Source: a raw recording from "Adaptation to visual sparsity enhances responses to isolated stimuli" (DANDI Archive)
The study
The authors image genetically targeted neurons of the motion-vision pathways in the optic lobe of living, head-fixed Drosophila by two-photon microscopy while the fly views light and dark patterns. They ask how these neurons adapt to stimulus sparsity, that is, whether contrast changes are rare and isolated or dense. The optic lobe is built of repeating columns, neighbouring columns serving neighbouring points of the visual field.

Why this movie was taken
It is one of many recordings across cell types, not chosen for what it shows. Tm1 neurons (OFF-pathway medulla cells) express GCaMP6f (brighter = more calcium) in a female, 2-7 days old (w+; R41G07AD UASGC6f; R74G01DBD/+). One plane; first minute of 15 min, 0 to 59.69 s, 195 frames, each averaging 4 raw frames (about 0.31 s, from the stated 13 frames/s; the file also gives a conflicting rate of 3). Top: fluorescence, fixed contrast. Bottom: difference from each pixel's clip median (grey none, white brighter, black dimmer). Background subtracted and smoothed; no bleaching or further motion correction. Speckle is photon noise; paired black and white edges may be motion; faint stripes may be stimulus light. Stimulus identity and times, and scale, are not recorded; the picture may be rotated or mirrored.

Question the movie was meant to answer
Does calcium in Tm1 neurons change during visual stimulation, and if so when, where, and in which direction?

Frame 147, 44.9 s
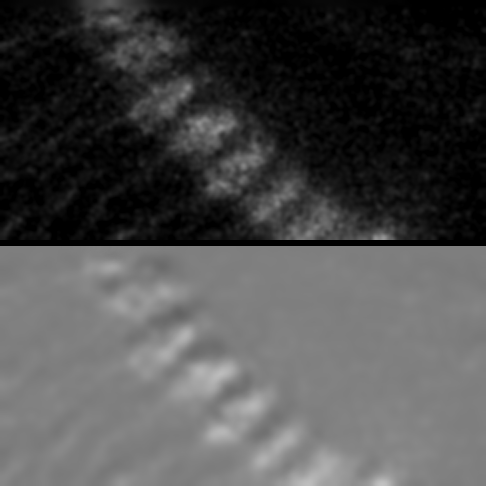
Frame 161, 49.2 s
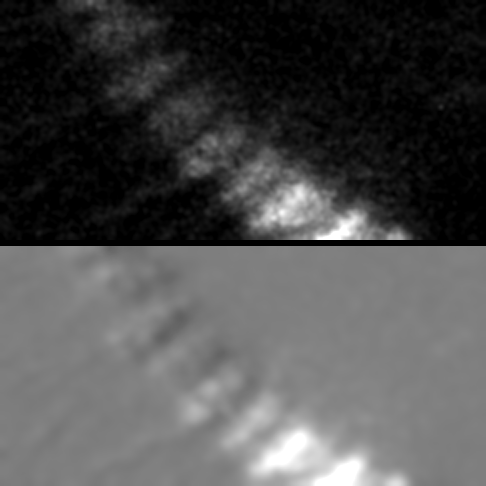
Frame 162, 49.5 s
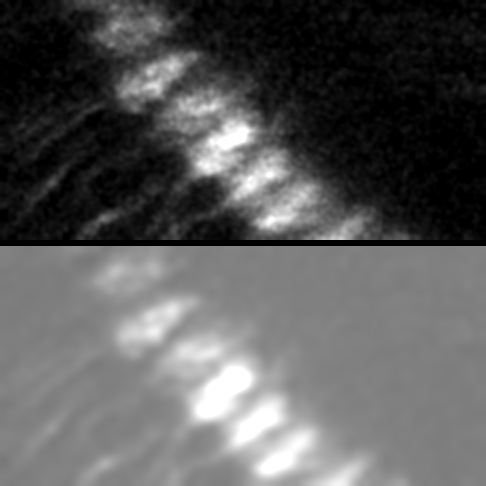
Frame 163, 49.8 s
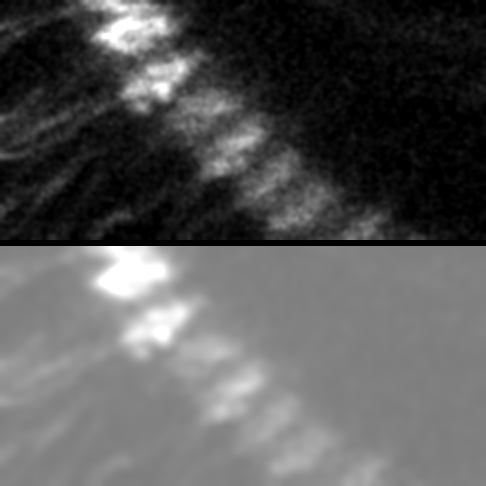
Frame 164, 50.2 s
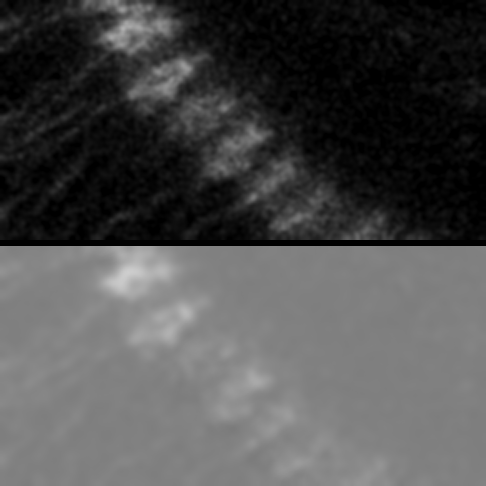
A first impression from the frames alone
Scattered single-column activity increases in the second cycle although the sweeps repeat. After the forward sweep at 19.7 s only the fourth arbor stands out, and after the reverse sweep at 25.5 s the row is quiet from about 26.8 s. One cycle later, after the equivalent sweeps at 44.0 and 49.8 s, several arbors flare singly (fourth at 45.8, fifth at 47.7 s) and the row stays raised at 52.6 and 54.5 s. A stimulus that repeats every 24.5 s does not predict this. It could be a change of internal state (behavioural state and octopamine are known to change optic-lobe gain), a non-repeating sparse stimulus added to the edges, or spontaneous activity after strong drive. The cause is inference; the difference between cycles is visible.

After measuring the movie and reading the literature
Fly OFF cells more active in second cycle
In two of two comparable flies, all 7 measured columns of Tm1 vision neurons were more active in the seconds after the strong sweeps of the second 24-second cycle than of the first (row average about three to five times higher), partly as flares of single cells; whether the stimulus was the same in both cycles is not known.

The decisive test could not be run: no stimulus log is available, so I cannot say whether the two cycles showed the same pattern.

Tm1 cells respond to darkening, one cell per column. A strong wave of calcium crosses the row at about 20.0, 25.4, 44.3 and 49.7 s, with weaker waves between, in a cycle of about 24.4 s. The first reader saw single columns flare after the strong waves of the second cycle but hardly after those of the first. The pixels agree. In windows shifted by exactly one cycle, the row average rises from 0.17 to 0.86 and from 0.14 to 0.60 dF/F, in 7 of 7 columns, and the same without registration. Flares of c3, c4 and c5 fill an arbor and its axon, so they are cells and not motion. The single-column part is smaller than it looks: matched counts are 1 to 3 and 0 to 5 events, so much of the rise is shared across the row.

A second Tm1 fly with the same sweep schedule rises in the same intervals, 0.12 to 0.37 and 0.16 to 0.44, again in 7 of 7 columns, with events 0 to 3 and 3 to 6. Its event result depends on threshold (3 to 3 in one interval at 0.3) and its quiet gaps also contain events. A change private to one animal is therefore less likely. Either excitability after strong sweeps grows with time, or the second cycle contained something different; I cannot separate these well. Strong-sweep peaks grow in 5 or 6 of 7 columns, but weak-sweep peaks do not grow consistently and fall in 7 of 7 columns of fly 1 between 7.9 and 32.3 s, so this is not a general gain increase. The two flies do not share a moment-by-moment course (r -0.10 and 0.30), a weak argument, because they may view different places.

Averaging four raw frames, smoothing and fixed contrast cannot create a several-fold difference between cycles within one clip. The one-minute excerpt does limit the result: only two cycles are seen, and a trend cannot be told from chance variation between cycles. Baseline drift is 14-26%, too small to explain it.

The nearest opened paper shows L2 dark-flash responses growing over minutes in saline controls (PMC7485980). What is left is the faster, between-sweep growth in two Tm1 flies. The source paper could not be opened; its abstract does not mention this.

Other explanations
1. Different stimulus content in the second cycle, such as added elements or a stronger edge (about 35%). For: both flies rise in the same cycle; strong-sweep peaks grow while weak ones do not do so consistently. Against, weakly: detrended row means of the two flies do not follow each other (r -0.10 at 45.8-48.9 s, 0.30 at 51.4-55.7 s), but the planes may view different places, so this cannot exclude it. Raw correlations there are 0.54 and 0.73, mostly common decay.

2. Behavioural state or octopamine (about 15%). For: gain changes linked to state are known (PMC9651947). Against: two flies change in the same cycle; estimated tissue motion shows no consistent relation. Behaviour was not recorded, and arousal locked to stimulus onset in both flies stays possible.

3. Motion, focus, display or baseline drift (under 5% as the main cause). For: raw baseline rises 14% (fly 1) and 26% (fly 2) by 55.5-56 s (these frames may include residual activity). Against: too small for a several-fold rise; unregistered data agree.

4. Slow GCaMP decay after a larger sweep (under 5% as the whole cause). Against: fly 1 rises again, 0.55 at 45.2 s to 1.38 at 46.2 s, and the late parts of the windows still differ in both flies.

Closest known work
Nearest, opened: PMC7485980. L2>GCaMP6f responses to dark flashes grow over minutes, also in saline controls. Same: an OFF-type response grows with time in the recording without a drug. Different: L2, full-field flashes, peak size averaged per 60 s epoch. What is left as new here: growth within the first minute in Tm1, in the interval between sweeps, partly as single-column flares.

PMC9651947 (opened): trial-to-trial gain shared across visual projection neurons, weakly and negatively correlated with walking. Same: repeated stimuli give variable responses. Different: optic glomeruli; shared gain.

PMC8371135 (opened): Tm1 responds to OFF bars and not ON bars; CDM tested in Tm9. Different: stimulus-averaged.

PMC10256145 (opened): same Tm1 split line; contrast normalization changes response time course. No cycle effect in the passages read.

PMC3411070 (seen in search only): octopaminergic modulation of contrast sensitivity.

PMC7003801 (contrast adaptation, Matulis 2020): attempted, not in the open collection.

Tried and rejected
Tissue motion as cause: no consistent relation to activity, and unregistered data give the same rise. Focus and bleaching: baseline drifts upward by 14-26%, too little. Frame repeats and saturation: none and minor. General gain increase: rejected, since weak-sweep peaks do not grow consistently and fall in 7 of 7 columns of fly 1. Shared event times between flies: no convincing detrended correlation, though one quiet window gave r 0.56, so this measure is noisy. My earlier unmatched event counts (2, 0, 6, 6) were replaced by exactly matched ones (1 to 3, 0 to 5). The first registration script failed and was rerun. L3 and Mi1 as controls: not informative.

